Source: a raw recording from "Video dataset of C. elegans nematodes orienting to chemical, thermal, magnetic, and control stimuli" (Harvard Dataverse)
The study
The authors film groups of C. elegans in chemical, thermal or magnetic gradients or fields and in control conditions, and use centroid tracks to compare migration strategies.

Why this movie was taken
It is experiment 8 of the magnetic condition, one of many assays collected for that comparison. Nominally 20-30 wild-type (N2) day-1 adults are placed together in a droplet at the centre of a 10 cm agar square; they can crawl away only once it is absorbed, at an unrecorded time. Coils apply a 0.65 gauss field; its onset and direction in the image are unknown. Single greyscale view, no fluorescent marker: worms are small bright curves that merge when clumped and may leave or re-enter. Only the central ~36 mm is seen (roughly 56 µm/pixel, inferred). 360 frames, 5 s apart, about 30 min (inferred; no timestamps), so body undulations are not resolved. Background subtraction and dimming of static features also dim worms that stay put and leave dark halos around clumps. Fixed marks or scratches are taken to be plate features, reflections or pen marks of unknown meaning.

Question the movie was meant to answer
How do the worms move from the release point over time in an Earth-strength magnetic field, and are their paths biased in any direction?

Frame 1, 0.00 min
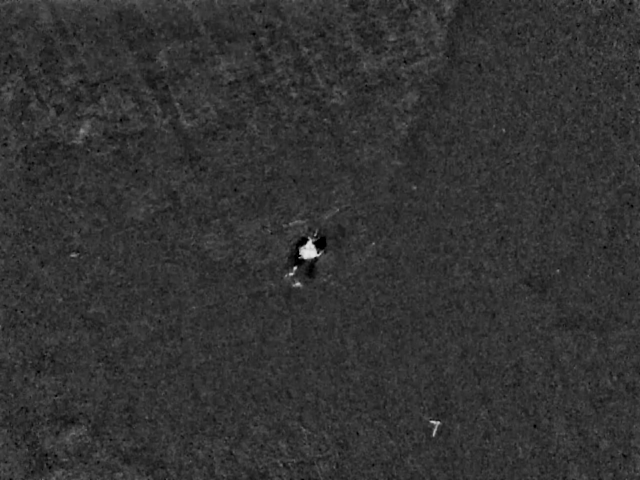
The system is a group of adult hermaphrodite C. elegans, each about 1 mm long, leaving a common release point on bare agar. A worm crawls by passing alternating dorsal and ventral muscle contractions along its body, and it steers by mixing forward runs with reversals, sharp turns and gradual curving. In a droplet it can only thrash, because surface tension holds it until the liquid soaks in. The experiment asks whether an Earth-strength field biases these paths. Earlier work proposed that the AFD sensory neurons, which also sense temperature, let worms orient to magnetic fields, but other groups have disputed this. A bias here would have to appear as a shared heading, beyond what release position or contact between worms would produce.

At the start, most of the visible animals are still packed at the release site, in a bright mass little more than a body length across, so they cannot be counted. Thin projections from its edge are probably single worms' bodies, and short bright pieces just outside it are probably the first animals to separate. Whether liquid still confines the rest cannot be told; the dark surround is a subtraction effect, not a droplet edge. With so few worms out, one frame shows no directional preference.

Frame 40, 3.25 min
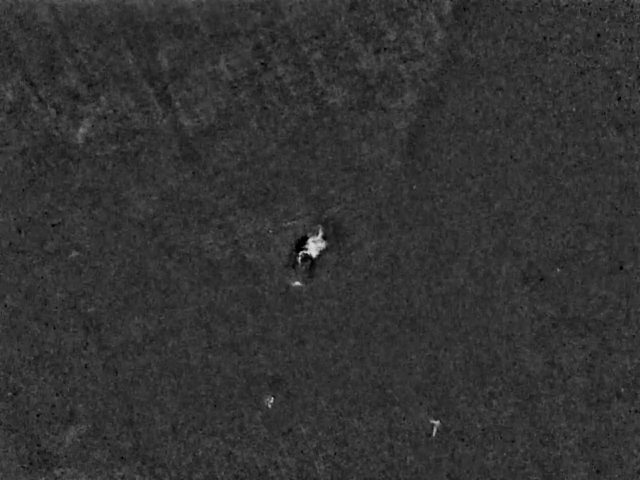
One worm has left and made a fairly straight run of roughly 8 mm in about two and a half minutes, at a net speed near 60 µm/s, its heading bending partway. At about 2.5 min it stopped gaining distance, and by 2.8 min it had retraced about 1.8 mm of its path, far more than a body length, before settling nearby in a more compact posture. This is probably a long reversal ending a forward run, followed by a pause or slow reorientation, though the individual movements are unresolved. In other work, worms newly removed from food reverse and turn often as they search locally, which would fit such a break without a magnetic cue.

The remaining animals stay aggregated but move: thin bodies project and withdraw, the mass shifts by about half a body length, and by 3.25 min a curved body loops from a looser edge. They may be starting to separate, or still be held by residual liquid and contact. The other bright piece beside the clump has not moved, so my earlier reading of it as a departing worm is doubtful. One track cannot show a shared heading.

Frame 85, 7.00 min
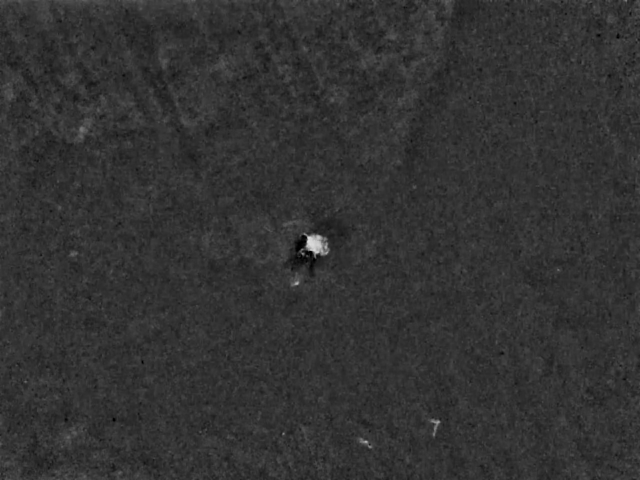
The lone worm probably spent minutes in slow local search and then began a new run. It gained little over 1 mm by 3.8 min, then netted only about another 1.5 mm by 6.3 min, its outline alternately compact and extended, as repeated pauses, reversals or turns would produce. In the next 40 s it covered about 4 mm, roughly 100 µm/s, an ordinary crawling speed. The new run lies nearly at right angles to its first, so this worm is not holding one heading.

A second worm made a brief sortie and came back. A slender body stretched from the clump, came clear of it by 5.33 min and passed the nearby bright piece, reaching almost 3 mm from the group's centre. It curled beside that piece near 6.0 min, then extended back toward the clump at 6.25 min and was gone from the gap seconds later. It was therefore able to crawl outside the group yet did not leave, so residual liquid cannot have been pinning every animal. N2 worms are normally solitary, so wet agar, contact or a simple reversal seem likelier reasons for its return than social attraction. The nearby piece itself stayed in place, and its apparent change of shape is partly this visitor. Group bias remains untestable.

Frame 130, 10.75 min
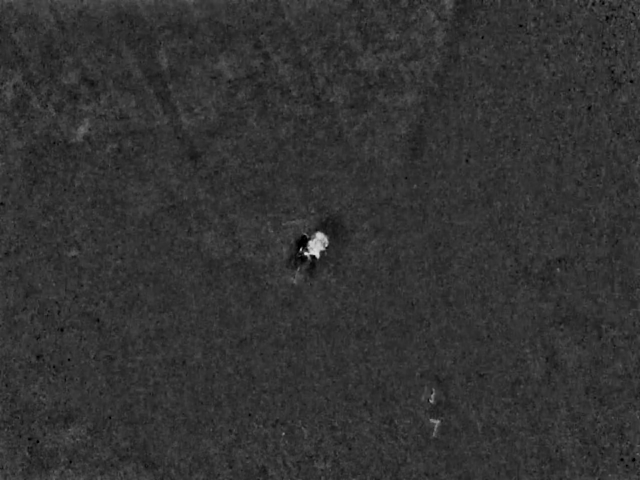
The lone worm continued its run out of view, and a single worm, probably the same one, came back and resumed local search. It turned sharply and crossed the edge of view at about 7.4 min; at about 7.75 min a worm re-entered some 3 mm farther along that edge, so the path between is unknown. This worm crawled about 4 mm in 35 s, near 110 µm/s, and bent by roughly 60° to 70° for a further 3 mm. After 9.3 min it turned sharply aside, and from 9.5 min it doubled back about 1.3 mm and slowed, its body tightly curved, as a reversal and sharp turn would produce, though neither is resolved. It covered at least 10 mm yet ended no farther from the release site, which fits search with repeated reorientation better than steady guidance by a field.

The aggregated animals keep rearranging: two bodies extended together on the far side near 7.2 min and withdrew, the mass changed from broad to elongated and short bodies appeared at its edges, but no one clearly departed. The nearby piece has faded, through movement or the dimming of a stationary worm. Residual liquid remains a plausible restraint, and group bias is still untestable.

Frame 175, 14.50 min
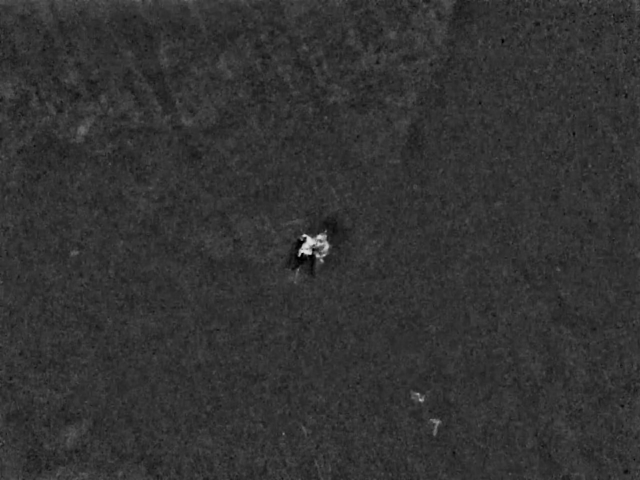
The lone worm is still searching locally, and its path now closes into a loop. From 10.75 to 12.5 min it made three legs of roughly 4, 2 and 2 mm, at net speeds rising from about 65 to 100 µm/s, turning sharply in the same sense between them, and returned to within about 1.2 mm of its start. A bias toward bending dorsally or ventrally could produce such one-sided turning, as could repeated reversals and sharp turns, which are unresolved. It then shuttled rather than rested: after 12.67 min it went on about 0.9 mm, came back nearly 2 mm by 13.5 min and returned about 0.9 mm by 13.67 min, crawling almost 5 mm in all while ending under a body length from where it began. Only from then to 14.5 min did it nearly stay put. A looping, retraced path argues against a sustained heading, whatever the field.

The aggregated animals were compact at 12.0 min, then spread, and by 14.5 min gaps separate two lobes fringed with thin bodies. Soaking or drying of residual liquid may be loosening their contact, but reshuffling alone could do the same. Nobody has clearly departed, so group bias remains untestable.

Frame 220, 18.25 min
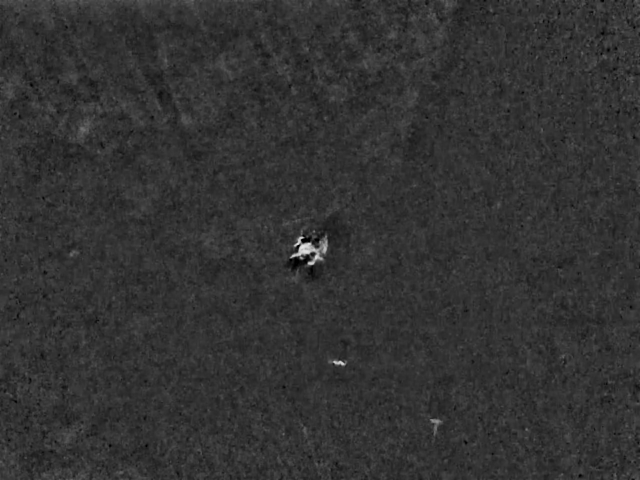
The lone worm is relocating, now partly back toward the group, but through runs and backtracks rather than one clean breakout. It barely shifted until 15.17 min, went about 1.5 mm one way and by 16.34 min was almost back where it began, as a reversal or sharp turn would produce. It moved off and turned sharply near 17.0 min, ran about 2.5 mm in 20 s, near 130 µm/s, then backed about 1.8 mm by 17.6 min. A second run of about 2.5 mm at 85 µm/s, its body extended and sinuous as in crawling, left it roughly 4 mm from its 17.0 min position. It is now roughly 7 mm from the release site, down from over 10 mm. In other work, local search often gives way to longer runs over tens of minutes off food, though only about half of individuals show a clear switch [PMC12310198], and the return here is probably chance.

The aggregated worms remain active but together: they opened, drew compact around 16 min, then loosened again, with slender bodies along the edge. A curved body lay clear of the edge at 15.75 min and was gone by 16.34 min, and another was briefly clear at 16.84 min. This back-and-forth weakens my suggestion that drying is progressively freeing them. Group bias is still untestable.

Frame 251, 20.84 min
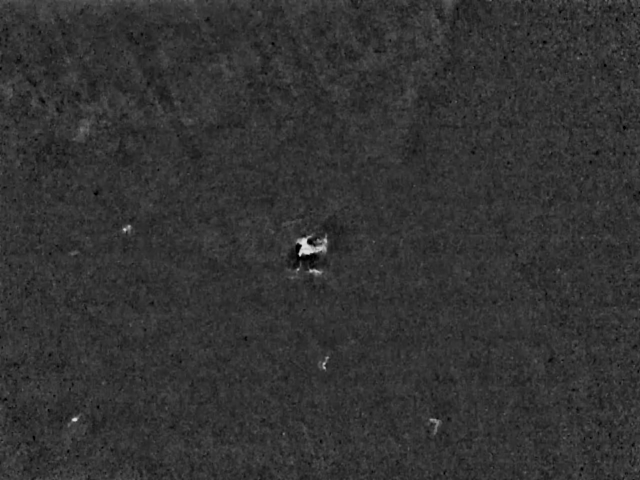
Two worms have now clearly escaped the group and begun long forward runs. A body stretched from the clump's edge at 19.0 min, and by 19.50 min one worm was about 6 mm out with a second clear behind it. They left within about half a minute from the same side, perhaps where residual liquid had thinned or drained, which partly revives my drying idea, though that film is not visible.

The first ran about 4 mm near 200 µm/s, stalled for roughly 10 s, and ran another 7.5 mm near 185 µm/s. At 20.34 min it moved back about 1.5 mm, then swung round onto a new outward course, exceeding 230 µm/s over its last 15 s, as a reversal followed by a turn would produce. It is now over 16 mm from the release site. The second ran near 140 µm/s, paused around 20.3 min, and bent the other way. Their similar initial headings may reflect a shared exit, and their later headings differ by roughly 70°, so they show no common bearing to the field.

At the clump, two slender bodies now lie almost detached, perhaps the next to leave. The earlier lone worm moved about 1 mm, then lingered, so its relocation did not last.

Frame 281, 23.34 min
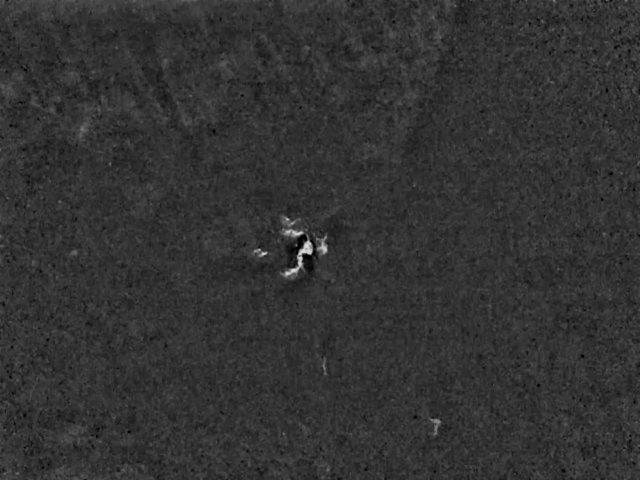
The group is now loosening on several sides at once, which is the best sign so far that whatever held it, probably residual liquid plus contact, is giving way. Until about 22 min single bodies kept extending and withdrawing around a dense core. From about 22.4 min one or more bodies lay fully clear of the mass, nearly 2 mm from its centre, moving along its flank rather than away. By 23.34 min the mass has opened into separate strands and small clusters roughly 3 to 4 mm across, with at least one worm about 3 mm out on the side used by the two escapees. The nearly detached bodies I expected to leave next did not clearly do so.

The second escapee slipped back twice, by about 0.8 mm each time, then ran at roughly 140 to 190 µm/s and reached the edge of view by 22.09 min. The first vanished by 21.25 min, probably also crawling out. The earlier lone worm changed posture but barely moved, so it was probably dwelling. Repeated departures toward one side could suggest bias, but uneven drying would also produce them, and the bodies now spreading elsewhere argue against a single heading.

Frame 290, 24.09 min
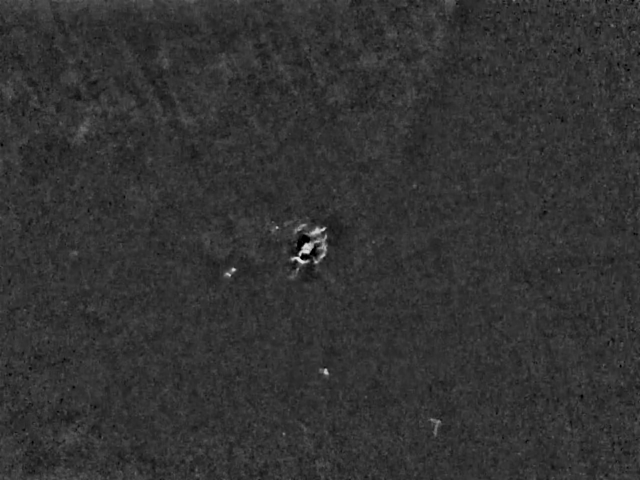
The newest departing worm is now clearly separated, about 5 mm from the release site, but it is interrupting its run to reorient. It first moved outward about 1.4 mm in 10 s, slipped back slightly by 23.59 min, then went out and back again by 23.84 min. By 24.00 min it had shifted partly back toward the group and off to one side, and it then set off again on a more oblique heading. This is what repeated reversals followed by a turn would produce, though its posture is too poorly resolved to confirm them. Unlike the two rapid escapees, it netted only about 45 µm/s.

At least one other worm came fully clear behind it, nearly 3 mm from the group's centre at 23.75 min, but was back near the clump 5 s later. The animals at the release site otherwise partly drew together again: the separated strands shortened and curved bodies now form an open arc along the opposite side. My reading that restraint was finally giving way was therefore premature, since reversible reshuffling fits equally well. The earlier lone worm went from extended to bent to compact without travelling, probably pausing or turning in place. This third exit toward one side remains explicable by a shared starting edge, and the new turn shows no fixed heading.

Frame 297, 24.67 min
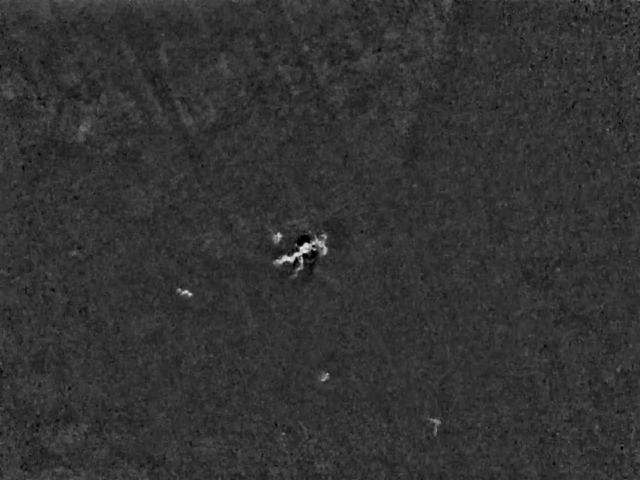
The latest departing worm has resumed outward crawling, but in bursts rather than one smooth run. It advanced at roughly 150 µm/s at first, almost stalled from 24.17 to 24.34 min, then veered obliquely and moved at about 130 µm/s, slowed again and bent partly back the other way. It is now about 7 mm from the release site, having netted about 80 µm/s. Brief pauses or reversals with steering corrections would produce this, and the shifting heading gives no sign of a bearing held to a field.

At the release site, one or two bodies along the edge pulled clear by 24.50 min, on the side facing the earlier exits. By 24.67 min a compact body sits alone nearly 2 mm out, without travelling farther, so it may yet rejoin. The other animals drew into a thick strand reaching toward that same side, while the opposite arc shortened. Shared exit along a thinner or drained liquid edge remains the simpler explanation, though a common bias cannot be excluded. The earlier lone worm barely moved.

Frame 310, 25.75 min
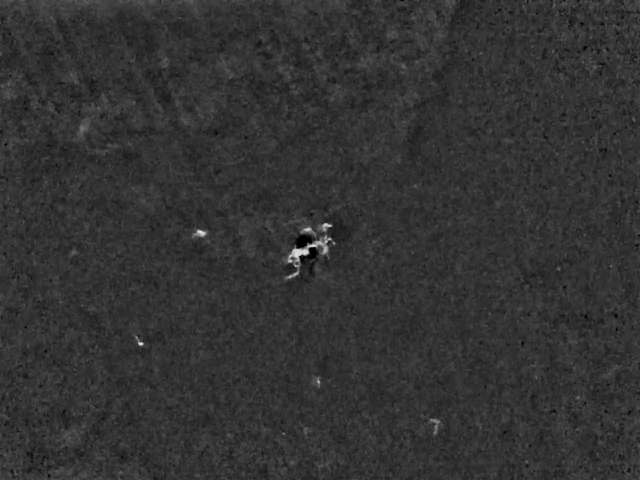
At least one more worm has started a forward run from the same side of the group. The compact body just outside the clump resolved into two by 24.84 min, so it was probably two worms in contact. One made a short sortie of over 1 mm and backed up again; the other drifted back toward the mass and merged with it near 25.25 min. From then the outer worm crawled outward at roughly 100 to 120 µm/s, to about 6 mm from the release site. One of a touching pair leaving while the other rejoins shows that exit is still reversible.

The earlier departing worm backed up about 1.2 mm between 24.84 and 25.09 min, turned obliquely, ran at about 150 µm/s, then slipped back again after 25.59 min, as run-reversal-turn cycles would produce. It netted only about 60 µm/s, ending nearly 11 mm out.

Animals at the release site still extend and withdraw, and a body now projects nearly free on the opposite side. The repeated exits share a side, which could reflect bias, but a common release edge still explains them, and bearings of these two worms from the release site differ by about 35°. The original lone worm bent and straightened with little travel.

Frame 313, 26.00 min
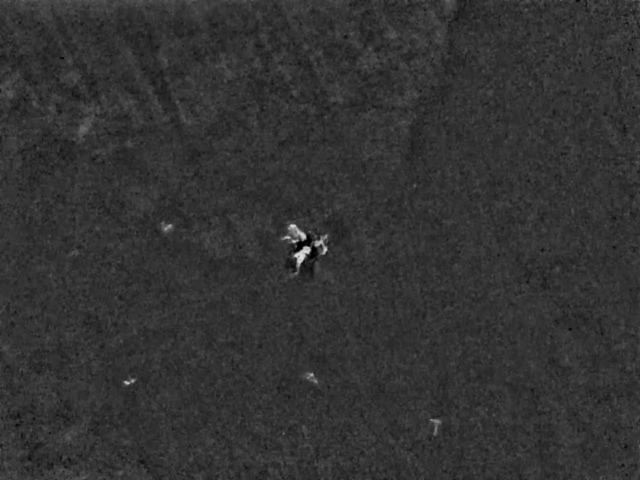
The two departing worms are now both in forward runs, but on headings nearly at right angles. The earlier one has come out of its last backward slip and crawled about 2.3 mm in 15 s, near 150 µm/s, curving back outward at the end; it is now roughly 12 mm from the release site. The newer one kept going away from the group at about 125 µm/s with a slight weave and is now about 8 mm out. Worms that shared an exit side but diverge this much fit individual run-and-turn steering better than a common field bearing, although two animals cannot settle it.

The aggregated animals regrouped into about three lobes with gaps between them. The body that looked nearly free on the opposite side did not leave: it drew back among the others, while a thick lobe and a slender body extended toward the side of the earlier exits. These could be the next worms to go or another reversible projection. The original lone worm changed posture and shifted only about 0.4 mm, so it is probably still dwelling.

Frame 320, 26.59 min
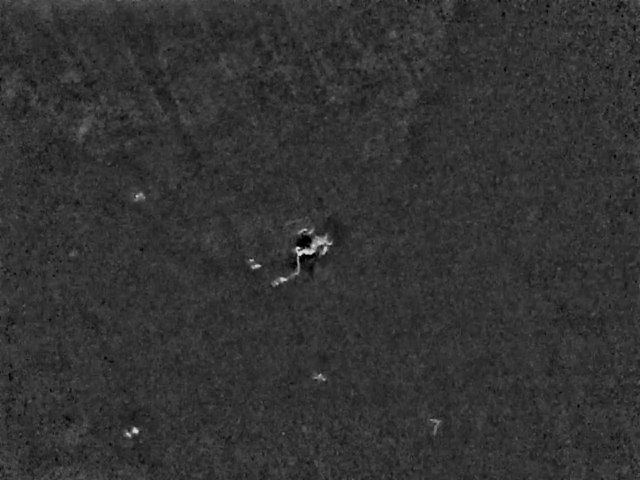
The group is releasing more worms on the same side. The projections I left open at 26.00 min have now yielded at least one more departure. They lengthened together until 26.34 min, broke into two separate bodies by 26.42 min, and one worm now lies about 3 mm out. Behind it, a strand over 2 mm long still joins the clump, too long for one adult, so it is probably two or more worms in line. Following along a shared wet track or a gap in residual liquid could produce this, but neither is visible.

Both runs I described at 26.00 min were interrupted. The newer worm advanced, slipped back about 0.8 mm, then went outward again. The earlier one paused, backed slightly, then ran at roughly 170 µm/s almost at right angles before curving outward. Reversals and turns would explain both. The shared exit side remains compatible with bias, but the three separated worms' bearings from the release site span about 60°. The original lone worm is still dwelling.

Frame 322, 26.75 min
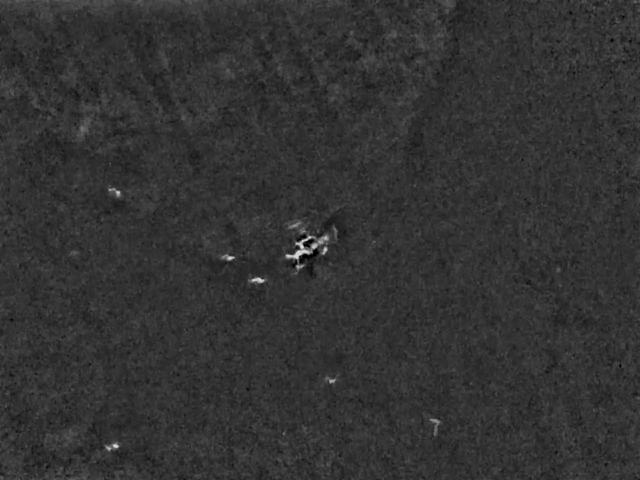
Four departing worms are now in forward runs together, and at least one more has separated from the group. The strand that was over 2 mm long broke by 26.67 min, confirming that it held more than one animal. Its outer worm sped up and now lies about 3.5 mm out, while a slender body behind it shortened and curled but stayed with the clump. The worm ahead of it and the two earlier departures each netted about 140 to 150 µm/s over 10 s, with no visible backward slip.

Three of the four headings agree within roughly 20°, and the fourth differs by about 45° to 50°. This is the closest alignment so far and would be expected from a shared bias, but the three left by the same side and the match spans only seconds. The original lone worm, now shifting about 0.7 mm, is going almost the opposite way.

The aggregated animals opened into a looser network, and slender bodies extend on both the exit side and the opposite side, so release may not be confined to one edge.

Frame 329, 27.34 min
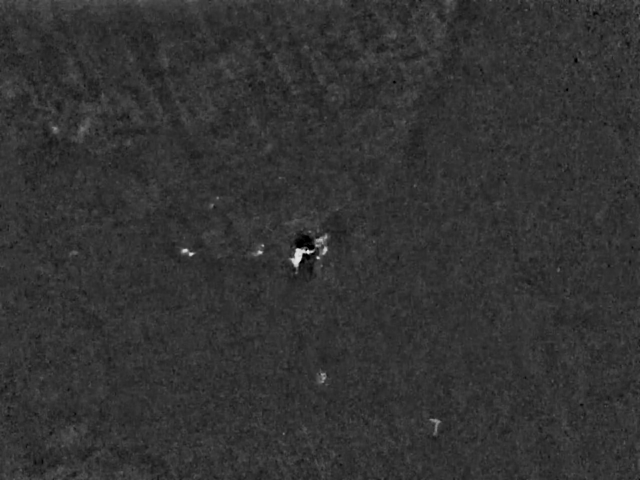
The group is releasing worms faster, and now over a broader front. At least two more separated: one crawled about 2.8 mm in 15 s, near 185 µm/s, from an edge well away from the earlier exit side, then faded from view; the other lingers about 3 mm out, turning or pausing. The remaining mass shrank and vacated part of its former area, as loss of members would produce, though tighter overlap would also shrink it. A wider exit arc weakens a single drained edge as the full explanation.

The brief alignment at 26.75 min did not hold. After 27.00 min two runners turned in the same sense, by roughly 90° and 60°; the leading worm of the latest pair netted about 170 µm/s, then stalled after 27.17 min; and a fourth reached the edge of view on a diverging course. Two matching turns could reflect bias, but individual steering explains them equally well. The original lone worm is still dwelling.

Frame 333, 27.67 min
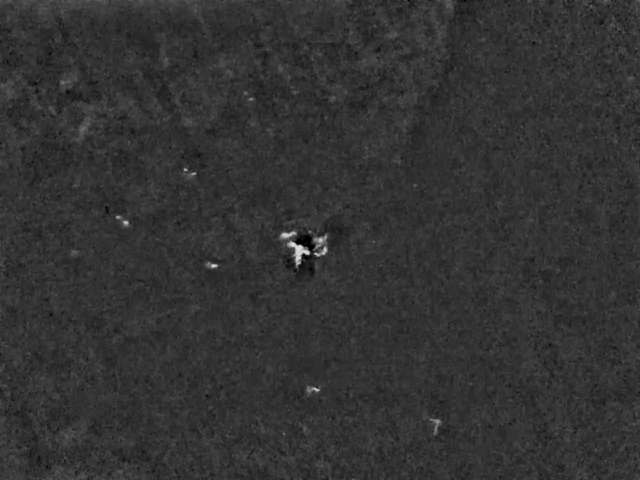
Several separated worms are running fast, and the group may be about to release another. The farthest of those clearly tracked netted about 200 µm/s over 20 s and is roughly 10 mm out. The nearest to the group, which had been lingering, turned outward and netted about 140 µm/s, ending its pause. A third turned by nearly 90° after 27.50 min. A faint fourth reappeared at 27.42 min and netted about 150 µm/s; it may be the worm that faded earlier, but its identity is uncertain. A fifth, probably the runner that had turned by about 60° before 27.34 min, is faintly visible some 16 mm out, having gone about 2.5 mm on that turned heading.

The final headings of the first four fall within roughly 60°, all outward through the same general sector, as a shared bias would predict. But worms leaving one side also tend to run away from it, these headings last only seconds, and the fifth worm's course widens the spread to about 100°.

At the group, a strand extended on the exit side and, by 27.67 min, a body about one adult long lies almost free; such projections have often withdrawn. The original lone worm coiled and straightened, shifting under 1 mm, still dwelling.

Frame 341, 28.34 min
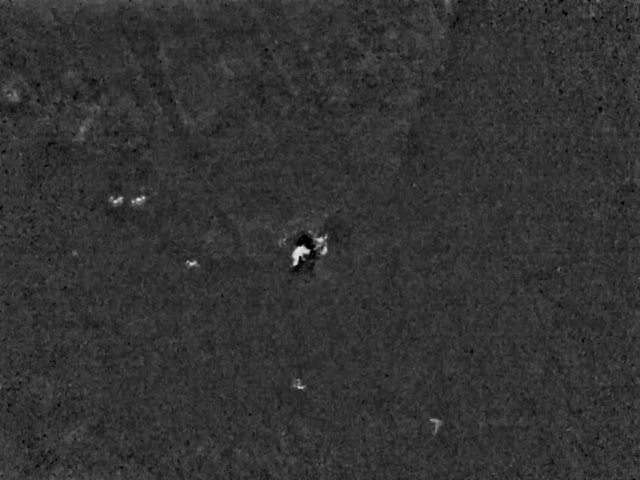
The outward surge has broken up: every runner still tracked reoriented within about half a minute. The farthest clearly visible one netted about 170 µm/s until 27.92 min, then kept turning in one sense until it had looped right round to an outward heading, at roughly 140 to 200 µm/s. The faint worm near the edge of view did the same some 5 mm away: it swung round in the same sense, then crawled outward near 150 µm/s. Sustained one-sided bending would produce such loops. The second clear runner slipped back about 0.7 mm, turned the opposite way and ran outward again. The nearest backed up about 1 mm before resuming, probably a reversal. Two of the clear runners now crawl outward about 1.2 mm apart on similar headings, but since each got there by a different turn, this is probably chance convergence. The 27.67 min agreement therefore lasted only seconds, which weakens it as evidence of field guidance.

The worm that had left from the other edge was lost from view. At the group, the nearly free body faded without a clear departure, while others drew into a thick strand. The original lone worm advanced about 1.3 mm and partly returned, still dwelling.

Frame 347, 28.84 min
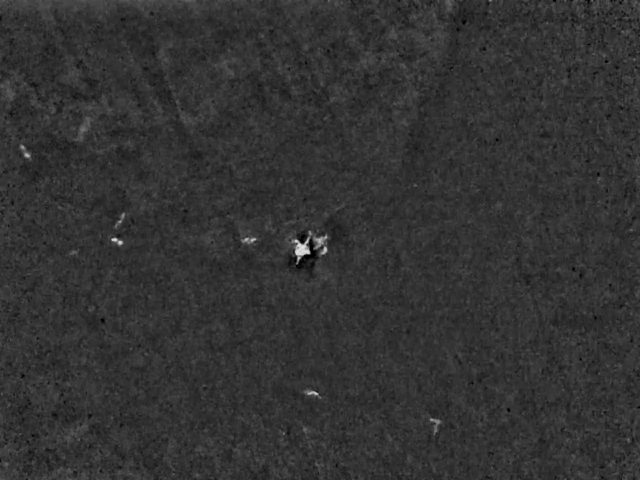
Another worm has left on the usual side, while the two runners that had briefly converged have parted, as individual steering would predict. The new worm separated by 28.42 min, slipped back roughly 0.6 mm near 28.59 min, then advanced again to about 3 mm from the clump. The farthest runner netted about 190 µm/s outward before bending near the end. Its companion dimmed around 28.59 min, then headed almost the opposite way at about 145 µm/s, as a reversal or sharp turn would produce. It is now about 1.2 mm from the third runner, which kept a steady outward run near 145 µm/s. This split supports chance convergence over a shared field bearing, though the exits remain one-sided.

The faint worm near the edge went out of view. The remaining animals changed from an arc to a mass with several projecting bodies, so they are active but still held. The original lone worm backed up about 0.9 mm, then burst forward about 1.7 mm in 10 s; this may be the start of a run or another brief bout of search.

